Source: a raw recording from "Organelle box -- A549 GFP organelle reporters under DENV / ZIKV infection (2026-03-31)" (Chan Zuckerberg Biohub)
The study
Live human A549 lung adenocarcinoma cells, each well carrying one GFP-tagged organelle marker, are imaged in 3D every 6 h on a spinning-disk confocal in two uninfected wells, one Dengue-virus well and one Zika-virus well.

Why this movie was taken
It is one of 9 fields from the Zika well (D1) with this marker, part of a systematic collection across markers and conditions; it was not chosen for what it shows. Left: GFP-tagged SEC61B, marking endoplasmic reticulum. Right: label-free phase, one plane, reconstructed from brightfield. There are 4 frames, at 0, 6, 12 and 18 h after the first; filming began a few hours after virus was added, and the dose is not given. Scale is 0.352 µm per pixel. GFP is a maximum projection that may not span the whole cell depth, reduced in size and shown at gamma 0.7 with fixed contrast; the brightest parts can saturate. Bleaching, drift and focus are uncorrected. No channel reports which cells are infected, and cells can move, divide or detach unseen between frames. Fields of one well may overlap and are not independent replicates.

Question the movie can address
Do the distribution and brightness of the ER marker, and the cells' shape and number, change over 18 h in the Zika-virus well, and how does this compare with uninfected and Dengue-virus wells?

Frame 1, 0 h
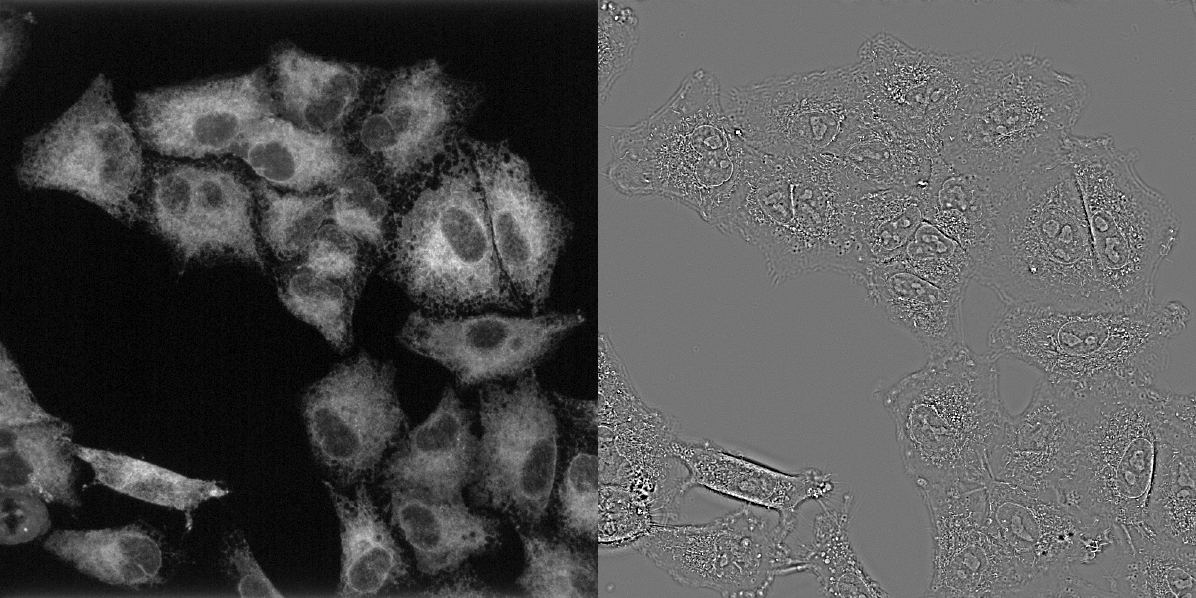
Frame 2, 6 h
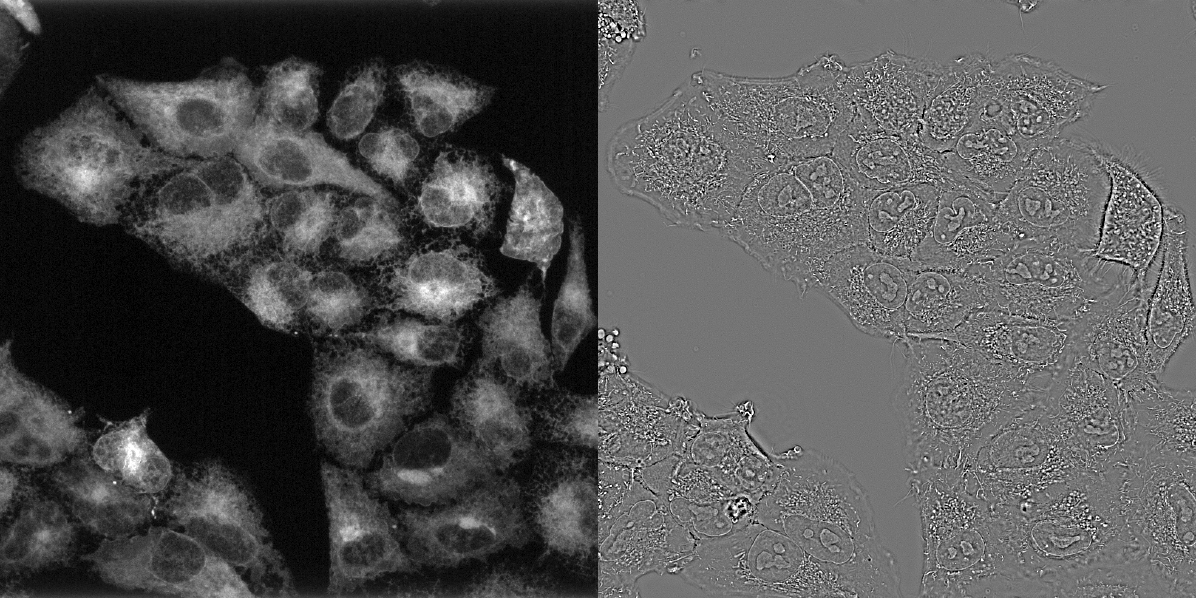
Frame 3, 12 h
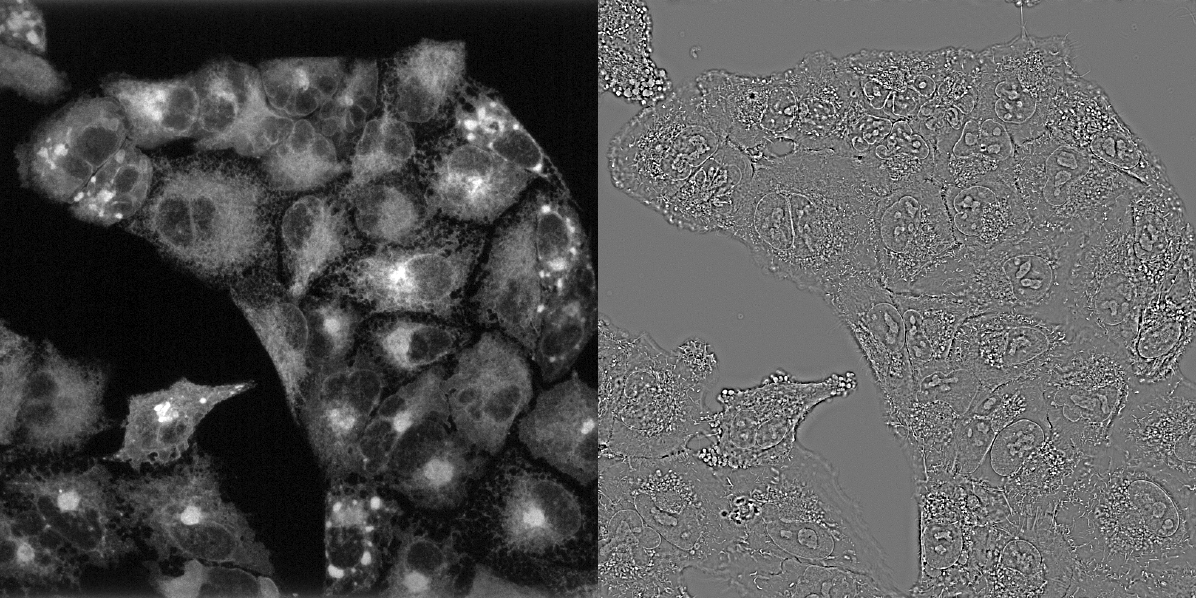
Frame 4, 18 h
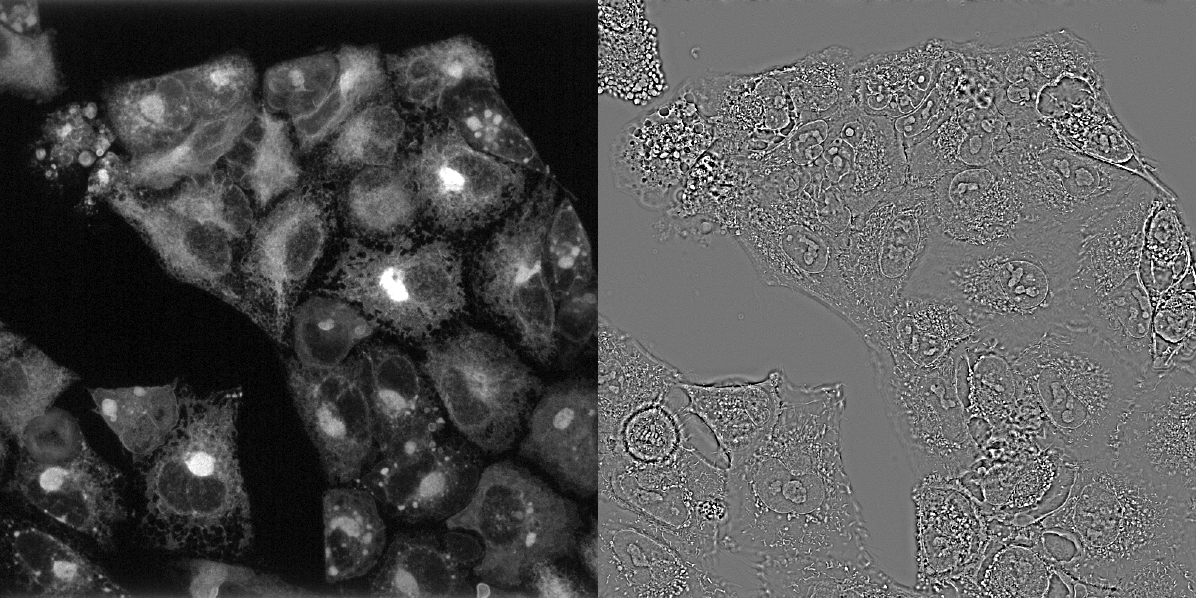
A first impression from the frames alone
Scattered ER clumps persist for 6 h in one traceable cell and become a rosette of rounder clumps as the network fades. Frames: at 12 h the cell has irregular bright clumps beside a clearly outlined nucleus. At 18 h a cell in the same place, with its nucleus on the same side, has rounder clumps grouped like petals around a centre. The surrounding ER is faint haze, and phase shows a retracted cell with a trailing strand. Clumps are therefore not always followed by disintegration within 6 h, unlike at the left tip. Inference: rounding and grouping suggest ER fragments that relax or fuse, perhaps gathered around the centrosome. Swollen ER, as in the paraptosis-like death reported for Zika in other work, is another option, although these clumps look filled rather than hollow.

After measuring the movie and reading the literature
Scattered ER clumps persist in retracting Zika-well cells
In the Zika-virus well, 5 of 7 plainly clump-bearing cells in the fields checked still held bright lumps of endoplasmic reticulum 6 h later, usually fewer and rounder, while the other 2 broke up; such lumps are already described in Zika infection, and neither their merging nor a special dimming around them is shown.

What speaks against the finding comes first. The title says that clumps gather into a rosette as the network fades. Neither half is firm. Automatic measurement of the group's spread gives slight shrinkage, slight growth or clear shrinkage depending on threshold. The cell's non-clump signal fell 15-28%, while neighbouring areas fell 28-33%. Individual clumps could not be matched between times better than chance (p=0.18). No channel marks infection or the centrosome, and 6 h spacing cannot show fusion.

What remains is persistence. At 12 h the cell on the upper-right edge holds irregular bright ER lumps; at 18 h a cell in the same place holds separate, rounder, filled lumps beside its nucleus. Ten lumps above 3 um2 are present each time, with about 40% of the outlined GFP. The nuclear pattern matches best at the expected place, moderate support for it being the same cell. Phase shows retraction, a trailing strand and a smooth lobe without granules.

How general is it? I judged by eye 7 plainly clump-bearing cells at 12 h: five among the detector groups in two Zika fields, and two at the left tip that the detector missed. Five of 7 still held clumps at 18 h; the two at the tip disintegrated. Four of the five are followed by position only. The count is small, not blind and from one well. Across 14 detector groups in Zika fields the clump number fell in 12, stayed in 1 and rose in 1, but it also fell in 4 of 4 groups in the other wells. At 18 h grouped clumps number 53, 82 and 35 in Zika fields, 8 in a Dengue field, and 1 and 0 in uninfected fields; Zika fields rank highest at 9 of 9 settings.

The best explanation is the known clustering of ER in Zika-infected cells, here in cells that retract. PMC10754076, opened, describes several clusters under 50 um2, a sparser network, merging and convergence. Gathering of modified ER at the centrosome region is reported in A549 cells (PMC13288479), but was not testable here. Injury-related fragmentation remains open; a swollen lumen is unlikely for the filled clumps.

Could the data handling have made this? Not the presence of clumps. But maximum projection, cell height, focus and saturation could each contribute to the grouping, sharper outlines and dimming. New, at most, is that clumps can outlast 6 h in retracting A549 cells. Dense imaging with dsRNA and centrosome markers would decide between stalled convergence and ordinary dying.

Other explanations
Overlapping probabilities.
1. Injury-related ER fragmentation, about 25%. For: retraction, smooth lobe, disintegration of both left-tip clump cells; one ZIKV_7 cell gained peripheral puncta (6 to 23) though it had a central body. Against: clumps were present at 12 h in a flat cell.
2. ER whorls (stress or GFP-driven stacking), about 15%. For: Sec61-beta labels whorls. Against: those are rings, these are filled at this resolution; clump groups rare in uninfected wells with the same reporter.
3. Swollen lumen or paraptosis, below 10% for the clumps: bright centres; the smooth lobe is dimly GFP-positive (6.1 against background 1.1), not plainly empty.
4. Lysosome or autophagosome cargo, about 10%: untestable with one marker.
5. Different cell at 18 h, about 10-15%.
6. Artefact: below 5% for clumps being present; but projection, focus or a height change could produce much of the grouping, sharper edges and dimming (maximum projection stacks clumps at different depths). Saturation at 12 h can make clumps look joined.

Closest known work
PMC10754076 (opened; text passages): nearest. Same: Zika, live ER marker, several clusters under 50 um2, sparser network, growth, merging, perinuclear convergence, a named "multi-RCs cells" class. Differs: HeLa, other ER marker, denser sampling; most small clusters vanish as one main compartment forms; passages read do not describe clusters in retracting cells. Left as new: only that clumps outlast 6 h in some retracting A549 cells.
PMC13288479 (opened): Zika/WNV in A549; replication vesicles and modified ER gather at the MTOC as one asymmetric aggresome-like cluster that delays death pathways. Not a rosette.
PMC8026990 (opened): Sec61-positive ER whorls under drug ER stress; rings, not flavivirus.
PMC9640912 (opened): live ER in Dengue-infected U2OS; rising perinuclear ER signal.
PMC6971992 (opened): review; ER-derived vacuoles and paraptosis-like death in Zika; vacuoles, not filled clumps.
PMC8265652 (opened): A549 Zika UPR and late death; no ER shape in the passages read.
PMC13517270 (opened): NS3 builds compartment-like structures.
PMC2668765 (abstract only): reversible ER fission in neurons.
PMC7708840 (abstract only): Zika tubular matrices in central ER.

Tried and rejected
- Claim in my first draft that dimming was mostly local: withdrawn after neighbour and lobe-free measurements.
- Claim that the group tightened from 6.2 to 4.1 um: withdrawn; automatic peaks disagree.
- "About three" persisting cells in ZIKV_7: corrected to two. One counted cell had mainly network and a central body at 12 h, and another gained puncta instead.
- Clump-by-clump matching: p=0.18.
- Nuclear identity of the second main-field cell: failed.
- First spot detector: picked up network texture. The second missed the left-tip cells at 12 h and gave 14 clustered hits in uninfected1_4 at 6 h; counts are relative only.
- Hollow clumps: not supported.
- One Dengue field only; five-movie limit reached.

